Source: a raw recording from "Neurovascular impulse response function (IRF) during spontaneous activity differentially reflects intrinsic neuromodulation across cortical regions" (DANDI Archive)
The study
The authors use widefield imaging of the dorsal cortex of awake, head-fixed mice to ask whether the coupling between spontaneous neuronal activity and haemodynamics depends on neuromodulation by norepinephrine or acetylcholine. Pupil, whisking and body movement track arousal.

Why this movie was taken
It is one of many resting-state recordings, not chosen for what it shows; no stimulus or drug is stated. The female Thy1-jRGECO1a mouse has windows over both hemispheres, anterior up (the picture may be rotated or mirrored). Left: jRGECO1a, population neuronal calcium. Middle: GRAB-ACh, acetylcholine. Right: total haemoglobin (blood volume) from reflectance. All show the same field as change from each pixel's clip median: brighter is more, darker is less; black is outside the exposed cortex. Ranges: calcium ±6.8% dF/F, GRAB -3.0 to +4.7% dF/F, haemoglobin -2.5 to +2.6 µM. The 54 s excerpt comes from a 10 Hz recording of 6000 frames; movie frames are 0.3 s apart, but every second GRAB and haemoglobin frame is interpolated. Maps are smoothed; single cells are not resolved. Fluorescence was corrected for haemoglobin absorption, but vessel artefacts can remain; no motion or bleaching correction was added. Spatial scale not recorded. Pupil was 39% of eye diameter in the first 2 s (recording median 28%) and 22% in the last.

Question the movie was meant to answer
How do spontaneous calcium, acetylcholine and blood volume vary over time and across cortex, and how are they related?

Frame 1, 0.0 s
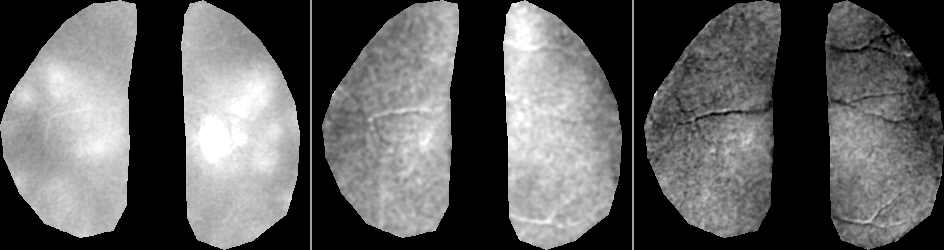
Three linked systems share this awake dorsal cortex. Thy1 drives jRGECO1a mainly in excitatory pyramidal neurons, so its signal reports pooled calcium from spiking and neuropil. GRAB-ACh reports extracellular acetylcholine, which in cortex comes largely from basal forebrain axons that are more active during arousal. Total haemoglobin follows blood volume. In other work, active neurons, interneurons and astrocytes relax arteriolar smooth muscle, so blood volume rises about a second or more after activity, while noradrenergic input can constrict the same vessels. With no stimulus stated, the recording asks how these signals covary as arousal drifts.

The mouse starts relatively aroused, with its pupil at 39% against a median of 28%. Calcium is above its clip median over much of the cortex, with patches in both hemispheres and the strongest focus in mid-posterior, medial cortex of one (call it the right; mirroring is possible), probably sensorimotor or parietal. Acetylcholine is more diffusely raised, especially in right frontal-medial cortex. Blood volume is near or below median, lowest in several surface vessels and lateral cortex; the vessels may be constricted, or the rise may not have arrived. Bright vessel lines in the GRAB map are probably residual haemoglobin artefact. One frame cannot establish order or cause.

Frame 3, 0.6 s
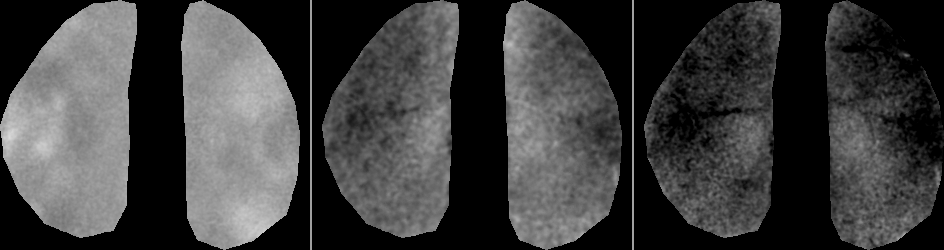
The pyramidal population's burst ends quickly: calcium at the right medial focus nearly halves by 0.3 s and is close to median by 0.6 s, while a smaller patch rises in left lateral cortex, probably somatosensory. This looks like activity being redistributed between cortical networks, though a travelling wave cannot be established at this sampling. jRGECO1a's own decay means that spiking may have stopped earlier.

Acetylcholine falls across both hemispheres, most in right frontal-medial cortex where it had been highest, and ends lowest in lateral cortex, probably as cholinergic axons release less and acetylcholinesterase clears what remains. Blood volume drops by about 1 µM almost everywhere, so lateral and anterior cortex, already low, end lowest and posterior medial cortex stays highest. A drop this uniform points to a shared vascular cause rather than a local one. Because vessels usually lag activity, it is unlikely to be a response to the burst just ending; noradrenergic constriction during the aroused state, or an earlier lull, are possible causes. The matching low lateral levels may partly reflect haemoglobin overcorrection of GRAB-ACh, and the interpolated midpoint cannot show which fell first.

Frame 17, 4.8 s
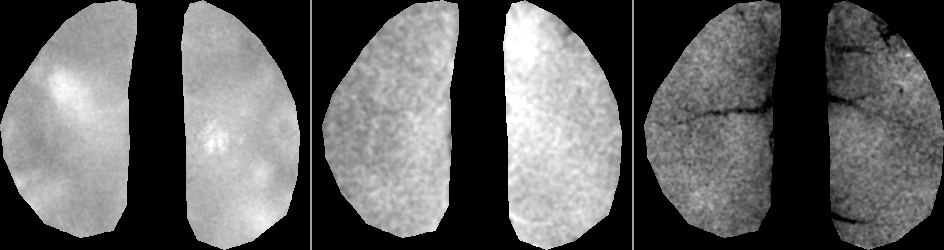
The cortex passes from an acetylcholine trough into an abrupt, double-peaked rise. GRAB-ACh stays low across both hemispheres until 3.0 s, is already near its peak by 3.6 s, eases at 4.2 s and peaks again at 4.8 s, each time most in right frontal-medial cortex. Basal forebrain axons are probably firing together as the mouse moves: body movement averages 13 to 15 mV over 2 to 6 s against a median of 5.

Pyramidal populations move first: at 2.1, 2.7 and 3.3 s calcium rises in both anterolateral cortices, probably orofacial motor-sensory areas, a near-mirror pattern probably coordinated by callosal or shared thalamic input. By 3.6 s activation spreads to medial cortex in both hemispheres with the first acetylcholine peak, and it returns almost everywhere at 4.8 s with the second. That order does not show that calcium activity caused the release.

Blood volume recovers by about 2 s while acetylcholine stays low, so haemoglobin overcorrection alone poorly explains the earlier GRAB fall. At both peaks the vessels and cortex beside the midline darken sharply, and between them, at 4.2 s, blood volume is raised widely, most in left anterior cortex. Such quick alternation is more likely brain movement or displaced venous blood than arteriolar constriction, and could inflate the GRAB peaks.

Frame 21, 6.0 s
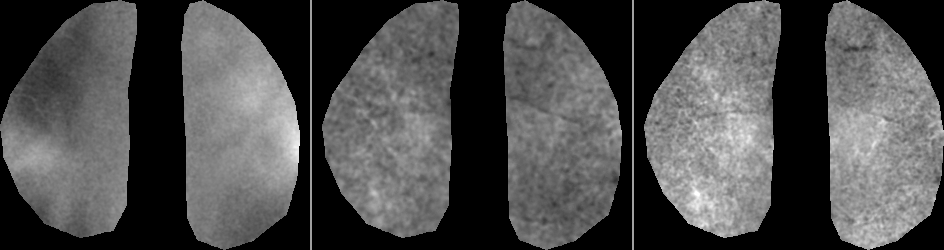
The acetylcholine surge collapses while blood volume rises. GRAB-ACh falls steeply in both hemispheres by 5.4 s and is close to its median by 6.0 s, with the largest loss in right frontal-medial cortex, where it had peaked. Cholinergic axons probably stopped firing, with acetylcholinesterase clearing the transmitter. The fall matches the fading of the vessel darkening, so brain movement may have inflated the peak.

Pyramidal activity keeps shifting. The left anterolateral and right medial foci hold at 5.1 s and fade by 5.4 s; both lateral cortices, probably somatosensory, then rise by 5.7 s. By 6.0 s left anterolateral cortex drops below median while the right lateral edge stays active, so that near-symmetry is brief.

Blood volume gains in every region from 4.8 s, by about 0.5 to 1.6 µM, most in left posterior and mid-posterior medial cortex. The right medial gain follows local calcium by about a second, consistent with neurovascular dilation, but gains this widespread suggest a shared vascular drive or recovery from movement too. Right frontal-medial blood volume rises no more than elsewhere, so absorption alone poorly explains the outsized GRAB loss there.

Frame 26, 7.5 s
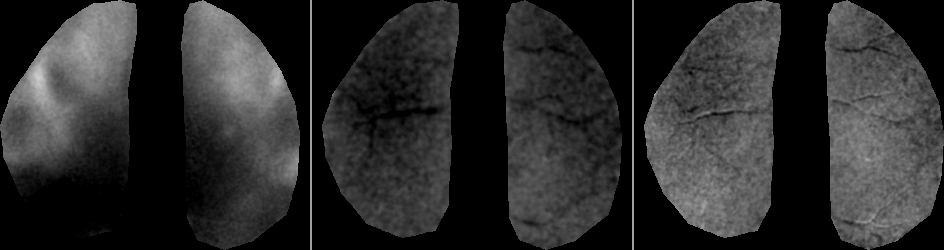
Posterior pyramidal networks fall quiet together while anterior ones stay active. Left lateral cortex, probably somatosensory, flares at 6.6 s beside a calcium trough in anterolateral cortex, then fades. By 7.2 s both anterolateral cortices rise. Within the next 0.3 s calcium collapses across posterior and medial cortex in both hemispheres, more deeply on the left. Such a fall below median probably means ongoing firing was withdrawn, perhaps through reduced thalamic drive or a synchronised silent state. Blood volume shows no matching posterior change, so absorption alone is unlikely.

Acetylcholine sinks from near its median to its lowest level so far by 7.2 s, deepest in left anterolateral cortex, consistent with waning cholinergic drive. Blood volume also recedes, left anterolateral cortex first, while posterior cortex holds it longer. This preceded the calcium collapse, so that collapse did not cause it. Paired bright-dark vessel edges suggest brain movement, which may distort all three signals.

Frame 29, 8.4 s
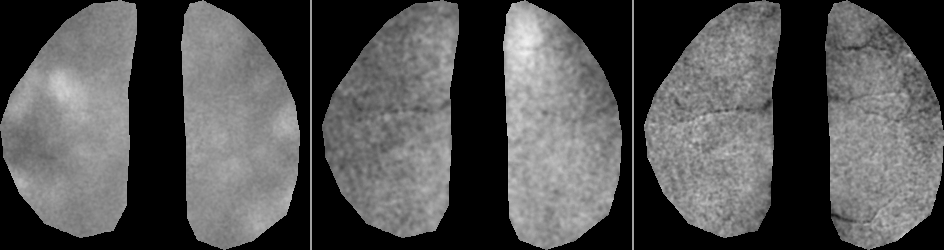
The posterior pyramidal networks come back on quickly, and acetylcholine then rises. Calcium returns near median across posterior and medial cortex by 7.8 s, leaving short-lived troughs in right central and left posterolateral cortex. The silence therefore lasted under about 0.6 s. That fits a brief synchronised pause and re-entry into firing, but only one frame caught it, so a transient artefact remains possible. By 8.4 s a focus flares in left anterolateral cortex, probably somatosensory or motor, beside low lateral cortex.

GRAB-ACh is still low at 7.8 s, so a large acetylcholine rise was not needed for calcium to recover. It then climbs over both hemispheres by 8.4 s, highest in right frontal-medial cortex, where the 4.8 s surge peaked, probably as basal forebrain axons fire again while the mouse moves (13.5 mV over 8 to 10 s). Vessel darkening now weakens, unlike at 4.8 s, so displacement of the vessels explains this rise less well.

Blood volume rises with it in every region, by about 0.3 to 1.3 µM, most in left anterolateral cortex, which had fallen lowest. A rise this widespread, shared with GRAB-ACh, points to a common arousal drive or residual haemoglobin signal more than to dilation around the small calcium focus.

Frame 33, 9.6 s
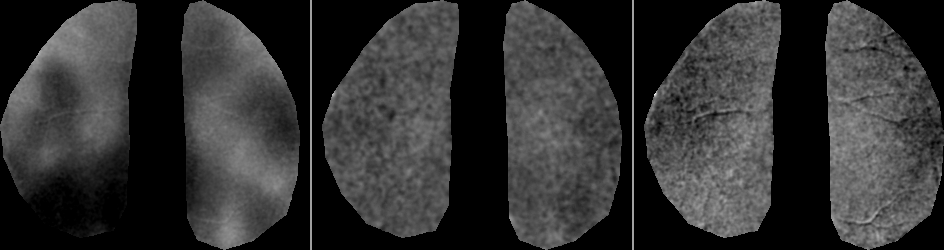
Pyramidal networks drop into deep, local silences as acetylcholine drains away. The left anterolateral focus fades by 9.0 s; that region then falls far below median at 9.3 s while a small posterolateral patch flares. By 9.6 s anterolateral calcium has partly recovered, but left posterior cortex has collapsed, and the right hemisphere shows patchier troughs around a still-active band. This probably reflects staggered loss and return of firing, like synchronised down states, although the sampling cannot establish a travelling wave. A repeat with shifting location makes a transient artefact less likely for the 7.5 s silence.

GRAB-ACh loses its right frontal-medial peak by 9.0 s, before these silences, and is below median by 9.6 s. In other work, low cholinergic tone favours synchronised slow activity; the same link here is only a guess.

Blood volume is little changed at 9.0 s, then falls in every region by 9.6 s, most in both lateral and anterolateral cortices and less in posterior medial cortex. It does not mirror the left posterior calcium collapse, and it falls in the same 0.6 s as GRAB-ACh, which suggests a shared drive or contamination rather than a response to the silence.

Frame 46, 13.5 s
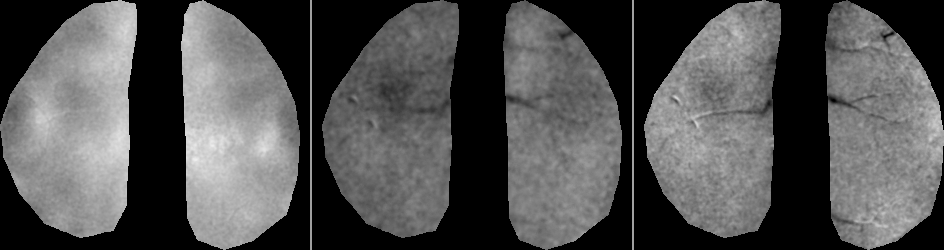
Pyramidal networks leave the local silences and reach a broad, bilateral activation. Left medial posterior calcium recovers much of its loss by 10.2 s, but left posterolateral cortex stays about 4% below median until 12.0 s, a far longer low than the earlier silences. Matching anterolateral foci appear by 10.8 s, then both lateral cortices, probably somatosensory, flare strongly at 11.4 s, suggesting shared callosal or thalamic drive. At 12.9 s the left flare site is a trough while the anterolateral pair is active; at 13.2 s both anterolateral cortices fall silent, and by 13.5 s calcium is raised over most of both hemispheres.

Blood volume has already risen modestly and widely by 11.4 s, dips at 12.0 s and is higher again by 12.6 to 13.2 s, with right posterior vessels filling, too early to be a delayed response to the lateral flares. Earlier recovery of firing or shared vascular drive is likelier.

GRAB-ACh stays low through that rise, deepest in right central and anterolateral cortex at 12.0 s, and is still below median at 13.2 s; its apparent recovery at 13.5 s is interpolated, so it cannot show whether acetylcholine rose before or after calcium spread. Body movement rises (16 mV over 12 to 14 s) and vessels darken abruptly. A left anterolateral patch stays low in both GRAB and blood volume near a recurring calcium trough, perhaps reflecting weaker local dilation.

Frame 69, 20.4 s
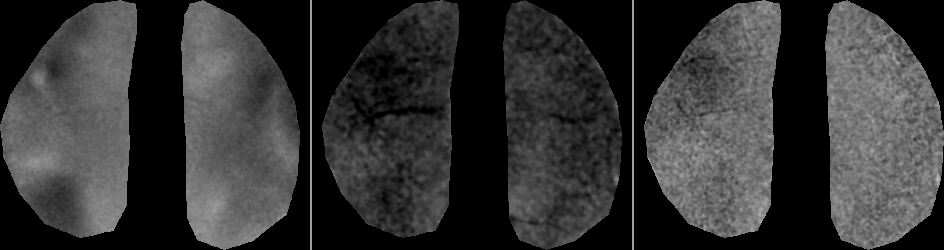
The pyramidal networks peak together, then fall into the deepest silence so far and recover. The broad activation strengthens to 14.1 s, with acetylcholine rising alongside it, and has broken up by 14.7 s. At 15.3 s calcium drops across nearly the whole field; anterior cortex recovers by 15.6 s, but at 15.9 s posterior and medial cortex collapse again in both hemispheres, below the display range on the left, while left lateral cortex, probably somatosensory, flares. By 16.5 s the silent cortex is near median and the flare site is a trough, probably as firing is withdrawn and returns region by region. Matching anterolateral foci appear at 18.0 s.

Acetylcholine is low during the silence, starts to recover by 16.2 to 16.8 s, peaks at 17.4 s and is already falling by 18.0 s. This peak falls in the most vigorous movement of the clip (24 mV over 16 to 18 s), as cortex and vessels beside the midline darken, so cholinergic release and brain movement are both likely. GRAB-ACh then sinks to a deep trough by 20.4 s. Calcium nevertheless rises broadly at 19.8 s inside that trough, so such activation does not need high acetylcholine.

Blood volume dips over both hemispheres at 16.2 s, least in posterolateral cortex, so the dip does not copy the silence. It falls again by 19.8 s, most laterally, then recovers by 20.4 s, except in left anterior cortex, as GRAB keeps falling: vascular and cholinergic signals separate here.

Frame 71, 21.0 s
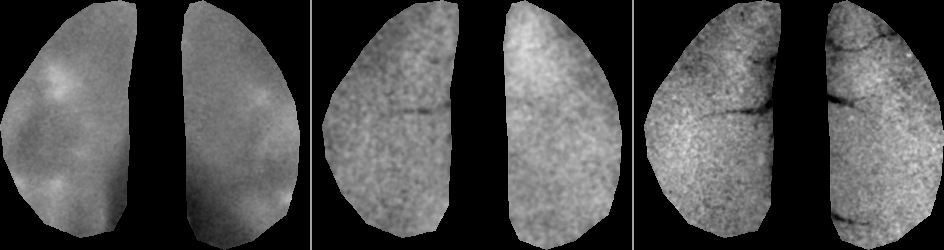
The medial posterior pyramidal networks fire in a brief bilateral burst as acetylcholine rebounds from a deep trough. At 20.7 s calcium rises over most of both hemispheres, strongest along the midline, probably in retrosplenial and medial parietal cortex. By 21.0 s it has fallen below median posteriorly, deeper on the right, while anterolateral foci appear, stronger on the left. Shared thalamic or callosal drive followed by withdrawn firing could explain this, but a drop this fast for jRGECO1a makes a movement contribution plausible.

GRAB-ACh is above median almost everywhere by 21.0 s, again highest in right frontal-medial cortex, consistent with basal forebrain firing as the mouse moves (21 mV over 20 to 22 s). Its 20.7 s value is interpolated, so it cannot show whether release preceded the burst.

Blood volume shows no matching medial gain, and dilation may still be pending; it rises mainly in lateral cortex of both hemispheres. Surface vessels darken sharply near the midline, as at 4.8 s, so brain movement may inflate the GRAB rise too.

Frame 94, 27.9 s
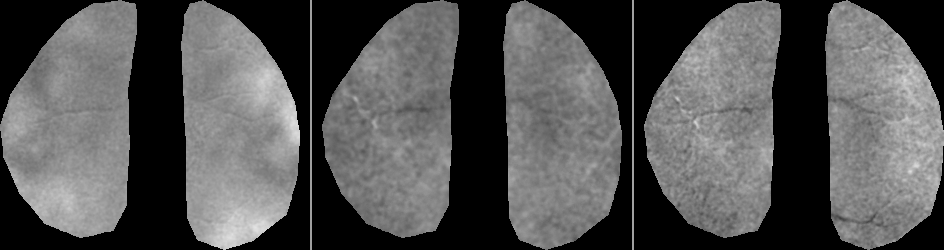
Acetylcholine and blood volume rise together just after the medial burst, and the pyramidal networks later fall into another widespread silence. GRAB-ACh peaks at 21.6 s in both hemispheres, and blood volume rises widely in that same sample, about 0.9 s after the burst. This could include the pending dilation, but the gain is weaker in medial posterior cortex, where the burst was strongest, so a shared arousal drive or haemoglobin contamination of GRAB is at least as likely. Both are near median by 22.2 s.

Both lateral cortices, probably somatosensory, are active by 22.2 s, and a right central focus flares at 24.6 s. At 24.9 s anterior and lateral cortices fire strongly in both hemispheres while central and posterior cortex drop. From 26.1 to 26.7 s calcium falls across most of both hemispheres, deepest in left lateral and posterior cortex, while small mirror-image anterolateral areas fire. Most silent areas are near or above median by 27.3 s. Shared thalamic or callosal input probably coordinates this pause and re-entry.

GRAB-ACh is slightly below median at 24.6 s, raised by 25.8 s and above or near median through the silence, so an acetylcholine trough is not required. Blood volume rises by 25.8 s, most in right anterolateral and lateral cortex, about a second after the anterior-lateral firing, and persists into the silence, fitting delayed dilation. GRAB and blood volume share right lateral gains, so contamination is possible.

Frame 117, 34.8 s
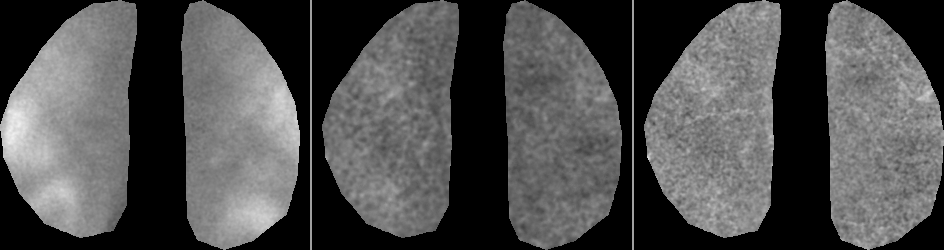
The pyramidal networks alternate between local silence and paired firing while acetylcholine drains and returns. Matching anterolateral foci at 28.5 s give way to mild, broad activation from 28.8 s with a small acetylcholine peak; posterior and medial cortex then drop at 29.7 s, and left posterolateral cortex stays low to 30.6 s. At 31.2 s both lateral edges, probably somatosensory, fire strongly beside a left anterolateral trough. By 31.8 s that pattern has inverted: lateral and anterior margins of both hemispheres are deeply silent around active central cortex. Such fast reversal suggests shared thalamic or callosal drive onto locally synchronised circuits. Gentler lateral and posterolateral pairs appear by 34.8 s.

GRAB-ACh is low by 30.0 s and flat through 30.6 to 31.8 s, so strong lateral firing did not need high acetylcholine. It recovers by 32.4 s, most in right frontal-medial cortex, probably through renewed basal forebrain release as the mouse moves again (22 mV over 32 to 34 s), peaks at 34.2 s and is near median by 34.8 s.

Blood volume falls only slightly during that cholinergic loss, so absorption alone explains it poorly, although opposite vessel contrast indicates some overcorrection. It rises by 31.8 to 32.4 s, about a second after the flares, chiefly in anterior and lateral cortex, suggesting shared vascular drive besides local dilation, and recedes by 33.6 s.

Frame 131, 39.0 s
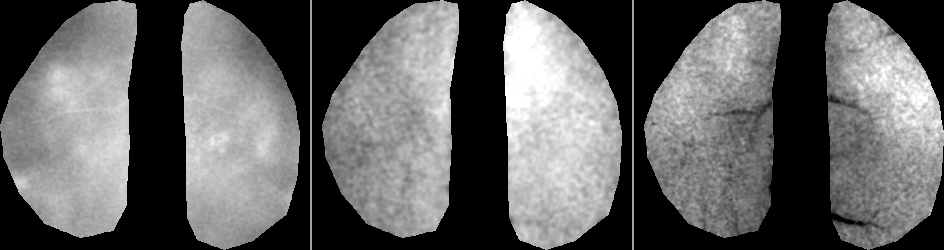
The pyramidal networks swing from the deepest silence so far to a strong bilateral anterior and lateral burst, and a large acetylcholine rise follows. Anterior cortex of both hemispheres is low by 35.7 s and recovers at 36.3 s. Calcium then collapses over left central cortex at 37.5 s, and by 37.8 s the silence covers most of both hemispheres, deeper on the left. Only 0.3 s later both lateral cortices, probably somatosensory, and anterior cortex fire strongly, staying active to 38.7 s, when the right anterolateral and lateral response is larger, while posterior cortex stays low. Withdrawn and restored thalamic or callosal drive could produce this reversal. By 39.0 s activity is more even.

GRAB-ACh is deep in a trough at 36.0 s and only slightly raised during the burst at 38.4 s, then surges by 39.0 s, strongest in right frontal-medial cortex. Renewed basal forebrain firing is likely as the mouse moves (16 mV over 38 to 40 s), but sharp vessel darkening near the midline suggests movement may inflate it.

Blood volume rises by 37.2 s, most in left anterior cortex, and again by 39.0 s in anterior and right lateral cortex, about 0.5 to 1 s after firing there, while medial posterior cortex is lower. The match in place and the right bias favour local dilation. Its pattern differs from GRAB's, so absorption alone poorly explains the surge.

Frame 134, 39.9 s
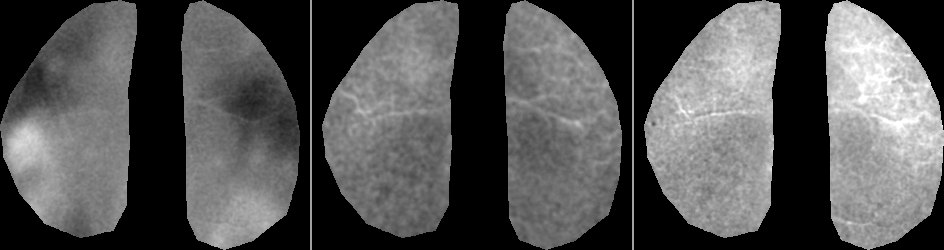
The acetylcholine surge falls by about half as blood volume climbs. GRAB-ACh is still moderately raised at 39.6 s, having lost most in right frontal-medial cortex, while surface vessels flip from dark to bright. Cholinergic release probably waned, but a drop this fast beside that reversal means movement probably inflated the 39.0 s peak. Vessels bright in both maps suggest haemoglobin overcorrection, which would raise GRAB rather than cause this fall.

Blood volume reaches its highest level so far by 39.6 s, most in right anterior cortex, about a second after the anterior and lateral firing. Its map closely matches where calcium had been raised at 38.1 to 38.7 s, including the right-sided bias, so this is the clearest sign so far of delayed arteriolar dilation following local activity, although movement may contribute. The apparent easing at 39.9 s is interpolated.

Pyramidal networks meanwhile fall silent in both anterolateral cortices, deepening by 39.9 s, as left lateral cortex, probably somatosensory, flares behind its trough without a right lateral match. The right trough lies under raised blood volume, so the vessels probably still reflect earlier activity.

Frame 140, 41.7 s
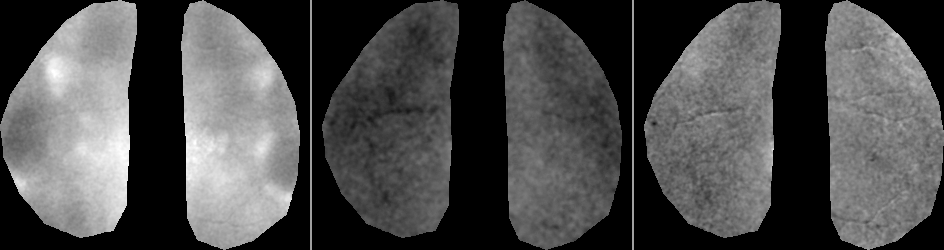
The pyramidal networks fall into a broad silence and reach widespread bilateral activation within 1.5 s, while acetylcholine and blood volume drain. At 40.2 s calcium collapses across most of left cortex and right anterior-central cortex, sparing right posterior cortex. By 40.8 s a right central-medial focus flares, and by 41.7 s calcium is high over most of both hemispheres, especially medial posterior cortex, although both lateral cortices lag. The anterolateral pair, probably orofacial, is active at 41.1 s, silent at 41.4 s and active again at 41.7 s. Shared thalamic or callosal drive could produce this delta-like alternation, but 0.3 s sampling cannot fix its frequency.

GRAB-ACh sinks to a low by 41.4 s, deepest in left and right lateral cortex, so this activation again does not need high acetylcholine.

Blood volume confirms the easing suspected at 39.9 s, losing most in right anterior cortex. Withdrawn dilation after the anterior silence is plausible, but vessels darken in both maps, so movement may contribute. Any dilation following the new activation is still pending.

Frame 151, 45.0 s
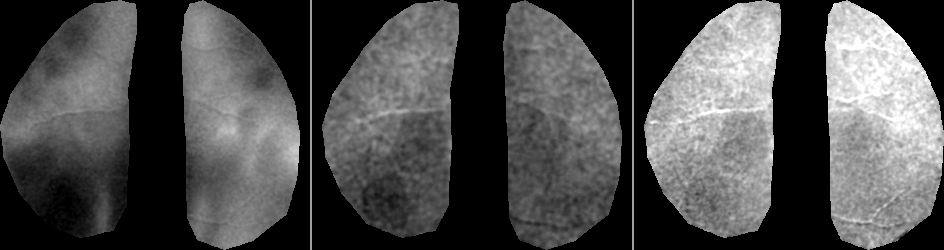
The vessels again respond locally, as at 39.6 s, following a strong bilateral burst of pyramidal firing. Calcium is near median at 42.3 s, drops over most of both hemispheres at 42.6 s with only small anterolateral foci, then left lateral cortex, probably somatosensory, fires first at 42.9 s. By 43.2 s both lateral and anterior-medial cortices are strongly active, leaving mirror-image, rounded central troughs by 43.5 to 43.8 s, probably through shared thalamic or callosal drive. At 44.4 s the lateral pair is deeply silent while the anterolateral pair fires; by 45.0 s silence occupies left posterior cortex.

Blood volume climbs from 44.4 to 45.0 s, most in anterior and lateral cortex, one to two seconds after that burst. It stays lower over the earlier central troughs and left posterior cortex, so dilation probably follows local firing, not only shared drive. After the 41.7 s activation blood volume gains only about 0.6 µM by 42.0 to 42.6 s and loses it by 43.2 s, without favouring the medial cortex that had fired most.

GRAB-ACh stays below median during the burst and recovers only modestly afterwards, mainly anteriorly. Its low patches and bright vessels match the blood volume map, so haemoglobin contamination may shape this pattern.

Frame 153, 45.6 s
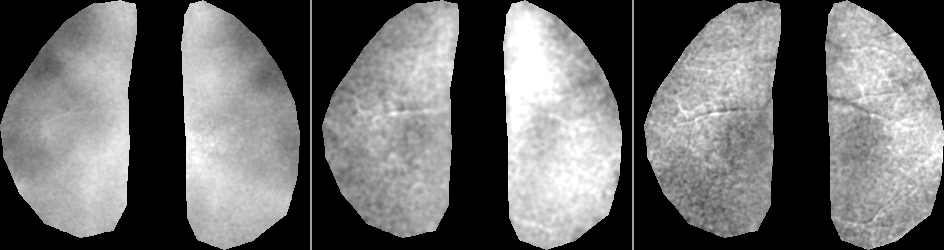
The pyramidal networks pass from a spreading silence to broad bilateral activation in 0.3 s, and acetylcholine surges with them. At 45.3 s calcium is still very low in left posterior cortex, while the silence has reached both lateral cortices and right medial posterior cortex. By 45.6 s calcium is above median almost everywhere, highest in medial posterior cortex; only small mirror-image anterolateral areas lag. Shared thalamic drive and arousal could restart firing this widely.

GRAB-ACh climbs from near its median to strongly raised, far more in the right hemisphere and again highest in frontal-medial cortex. Basal forebrain firing is likely, with body movement at 15 mV over 44 to 46 s, but its 45.3 s value is interpolated, so whether release came first is unknown. Surface vessels near the midline darken from their bright state, so movement may inflate both rises.

Blood volume recedes, most in anterior cortex of both hemispheres where the earlier dilation had been greatest, and hardly changes in left posterior cortex. That loss is similar on the two sides and so does not match GRAB's right-sided gain; absorption alone explains the surge poorly. Any dilation following this activation is still pending.

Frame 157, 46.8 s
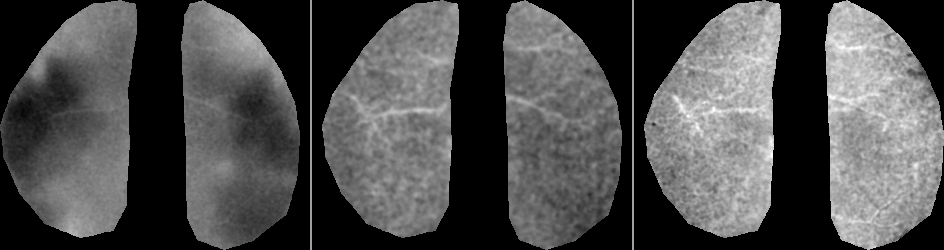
The pyramidal networks lose their broad activation and fall into paired lateral silences as acetylcholine drains away. By 45.9 s calcium has eased to modestly above median, with matching posterolateral foci remaining. Left lateral cortex, probably somatosensory, then flares at 46.2 s and drops well below median by 46.5 s. By 46.8 s lateral and adjoining anterolateral cortices of both hemispheres are deeply silent while the outermost anterolateral edges stay active, again suggesting withdrawn shared thalamic or callosal drive.

GRAB-ACh remains high at 46.2 s and is only slightly above median by 46.8 s, losing most in the right hemisphere. Waning basal forebrain release and acetylcholinesterase clearance would fit, although surface vessels also turn from dark to bright, so movement may exaggerate the loss.

Blood volume rises in nearly all regions by 46.2 s, including posterior and medial posterior cortex, about 0.6 s after the 45.6 s activation, then eases by 46.8 s in most, while left posterior cortex holds. The posterior gain probably includes the pending dilation, on top of a wider rise. It is not right-biased, so absorption alone poorly explains the GRAB loss.

